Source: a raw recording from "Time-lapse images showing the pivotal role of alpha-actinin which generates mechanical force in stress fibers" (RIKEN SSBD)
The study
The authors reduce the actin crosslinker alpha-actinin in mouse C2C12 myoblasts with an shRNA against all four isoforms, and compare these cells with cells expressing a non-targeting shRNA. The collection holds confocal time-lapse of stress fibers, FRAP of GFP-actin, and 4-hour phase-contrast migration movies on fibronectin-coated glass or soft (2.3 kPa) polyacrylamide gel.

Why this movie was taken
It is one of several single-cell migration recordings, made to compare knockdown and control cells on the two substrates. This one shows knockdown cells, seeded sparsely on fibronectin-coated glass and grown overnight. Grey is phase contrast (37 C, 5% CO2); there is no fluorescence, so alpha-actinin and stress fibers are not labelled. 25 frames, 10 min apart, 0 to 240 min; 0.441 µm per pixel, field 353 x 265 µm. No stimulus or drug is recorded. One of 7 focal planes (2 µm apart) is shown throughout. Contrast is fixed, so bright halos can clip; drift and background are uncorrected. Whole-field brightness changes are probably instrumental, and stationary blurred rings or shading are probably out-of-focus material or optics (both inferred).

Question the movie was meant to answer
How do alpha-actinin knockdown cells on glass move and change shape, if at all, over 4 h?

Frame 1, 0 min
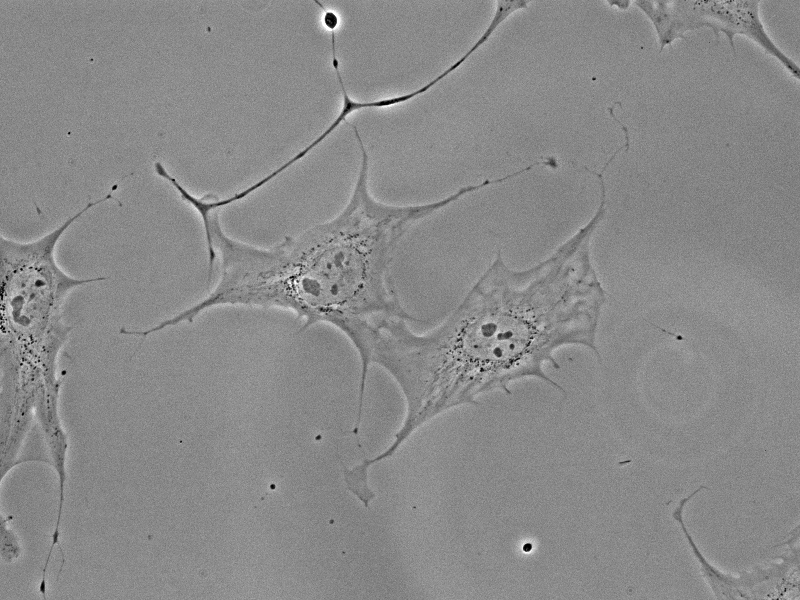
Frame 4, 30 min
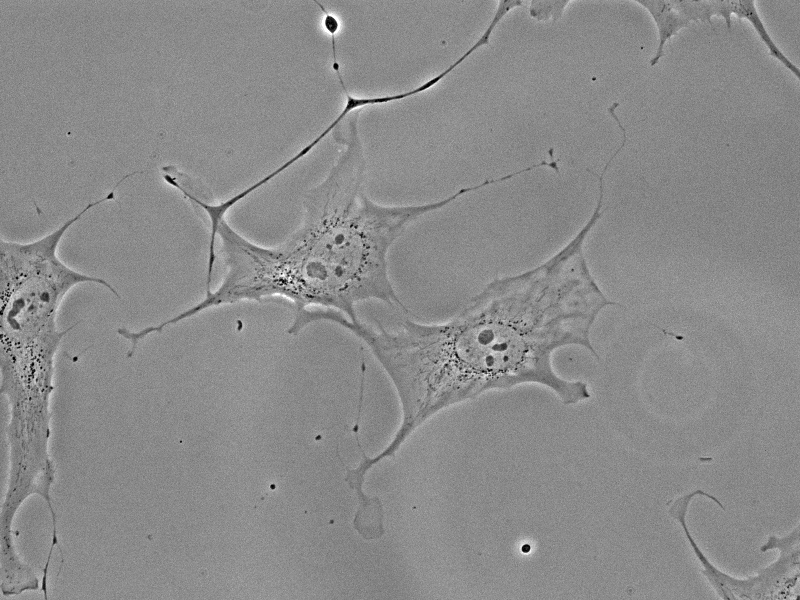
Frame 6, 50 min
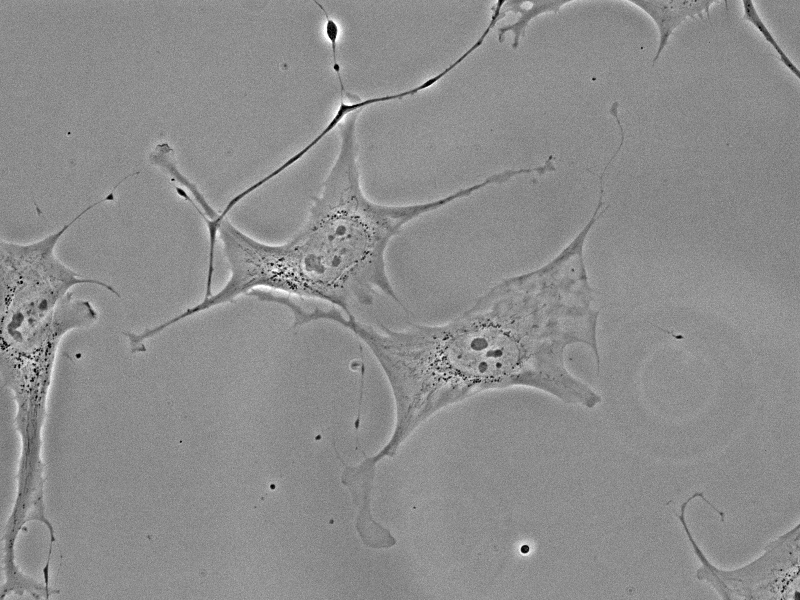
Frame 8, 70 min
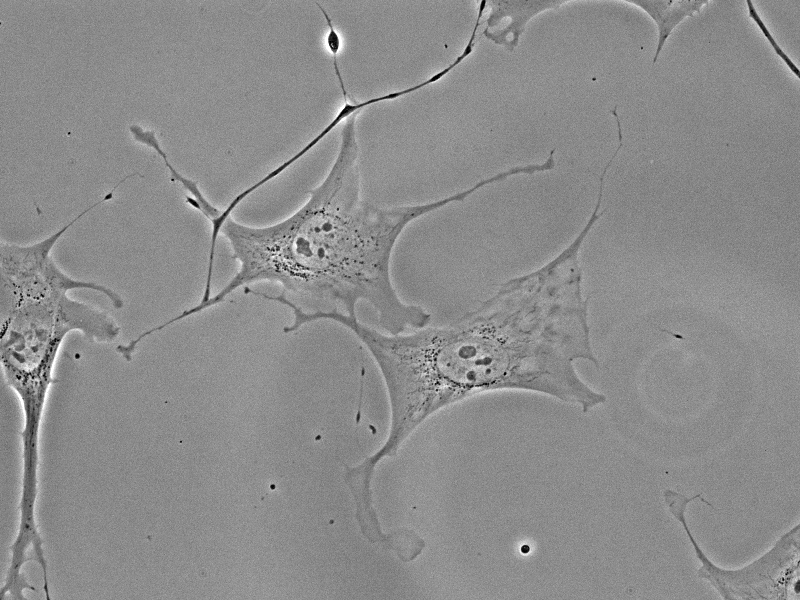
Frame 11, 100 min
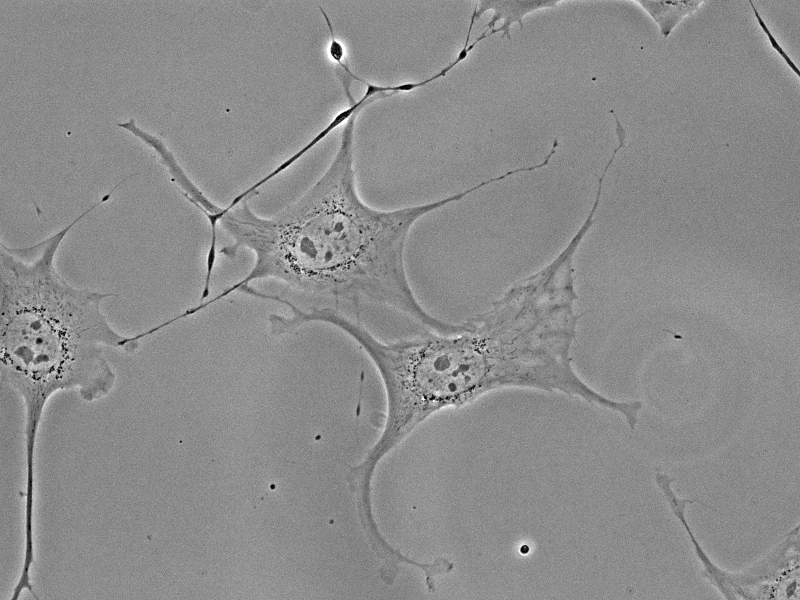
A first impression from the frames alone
A shed cell thread persists as a remnant, then is met by the lower cell's margin where a new protrusion starts. A thin thread hangs from the cell edge at 0-20 min. By about 30 min it looks detached and draws up into small dense pieces, which stay at nearly the same place as a spindle for over 100 min. The lower cell's margin reaches the spindle around 160-180 min. A lobe appears right beside it at 180 min, the spindle is no longer distinct by about 190 min, and this flank later sends out the long arm seen at 220 min. The notes do not mention the remnant. The cell could be reabsorbing, engulfing or just covering it, and the remnant could act as a local adhesive or signalling cue for protrusion. Left-behind retraction fibers are well known; that this one triggers a new front is my guess and rests on one event.

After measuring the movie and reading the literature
Shed cell thread shrinks, then is overrun
One thin thread broke off a crawling muscle precursor cell, drew itself together into a small lump over about two hours and was then overrun by a cell whose new arm began about 16 micrometres away, and one event cannot show whether the lump had any part in that.

The tests that would decide the first reader's idea could not be run: the other focal planes are not supplied, nothing is labelled, and there are too few remnant encounters to count lobes near and away from them. What follows is one event in one cell.

The thread is cell-derived. At 0 min it is continuous with a cell edge; by 20-30 min its top is free and it is two beads on a strand. A faint line at 10 min suggests the upper cell as parent, which is inference.

The beads are not stationary. From 30 to 150 min their separation falls from 26.9 to 8.1 um, and at 160 min they form one spindle. One fixed particle stays within about 0.4 pixel, so drift did not make this. The margin touches the upper end by about 150 min, so the last step is less certain. Three detached two-bead threads were seen: this one, one in KD_9 that merged, and one in KD_11 that barely shortened over 70 min. Convergence is thus 2 of 3, two of them judged by eye. Whether it is contraction or membrane tension is untested.

The lower cell's margin was advancing long before contact. At 190 min the spindle is still at full contrast; at 200-220 min it is a paler spindle inside the cell outline. The fixed particle keeps its contrast meanwhile, so a focus change did not cause it. Overrun is the simplest reading, but fusion or engulfment remains possible: in KD_11 a severed arm also kept its shape for 30-40 min after a narrow contact before spreading into a daughter cell.

The claimed link to protrusion is not supported. The 180 min lobe is about 16 um from the spindle at its nearest edge, and the same cell makes another lobe on its opposite flank without a spindle there. Against my reading, the lobe follows first contact within about 30 min and a faint strand leads from the spindle to its corner. An older faint arc near the lobe may be more than one fibre, so I do not offer it as the cause.

Artefacts: a single fixed plane cannot tell under from inside; 10-min gaps hide fast steps; clipped halos can hide the upper bead; frame averaging was used only for the faint arc. None makes the measured convergence.

Left-behind fibers, their uptake and signalling are well described; the nearest paper opened is PMC11473597, and footprints that guide polarity are in PMC8257581. What remains new is one convergence time course. The likely source paper could not be read. No difference between knockdown and control is claimed.

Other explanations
1. Remnant or strand cues the lobe. For: timing and faint strand. Against: 16 um apart, no lobe at the contact point, opposite-flank lobe (1 of 1 cell). About 6%.
2. Fusion with or engulfment by the lower cell. For: contrast halves within 10 min of overrun, with stable particle contrast. Against: spindle shape remains 20 min or more. The KD_11 comparison is weaker than I first wrote: there a severed arm kept its shape for about 30-40 min after a narrow contact at 170 min and spread into the daughter cell only once the bridge broadened at 210-230 min, so shape kept for 20-30 min does not exclude fusion. About 20%.
3. Loose debris: continuous with a cell at 0 min. Under 3%.
4. Drift, focus or splicing: see refB. Under 2%.

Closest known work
Nearest opened: PMC11473597 (passages), a migrasome review. Same: threads left by migrating cells, with detached swellings that persist and can act as attractants; its reference list includes vesicles from broken-off retraction fibers. Differs, in the passages read: no end-to-end convergence of two beads on a severed thread.
PMC8257581 (opened, passages): deposited footprints bias later polarity towards visited areas. Differs: patterned substrates and cell trajectories, no single visible remnant.
PMC11347286 (opened, passages): same cells and knockdown; no remnants in the passages read.
PMC7617726 (not opened, abstract): migrasomes released or taken up by recipient cells.
PMC4167701 (not opened, abstract): filopodial adhesions mature near advancing lamellipodia.
Left as new: one measured convergence time course, in a known kind of structure.

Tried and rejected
Tests that the claim needs and that could not be run: spindle in the other 6 focal planes (not supplied); lobe rate near versus away from remnants (too few encounters, and the 40 calls are used); membrane, actin or adhesion labels (none exist). No further test was run after the check.
Rejected: spindle stationary for >100 min; gone by 190 min; lobe right beside it.
Withdrawn from my first report: position kept within 3 px (it is about 6 px in y); shape retention as strong evidence against fusion; several fixed particles (one tracked throughout); the lobe as a product of an older fibre. A faint arc lies near the later lobe in averages of 2-3 frames, but it is weak in frames 10-16 and changes shape, so it may be more than one fibre.
Halo-peak margin tracing jumped between edges; only the kymograph is used.
Searches for severed-thread bead merging and fragment re-fusion found no close match.

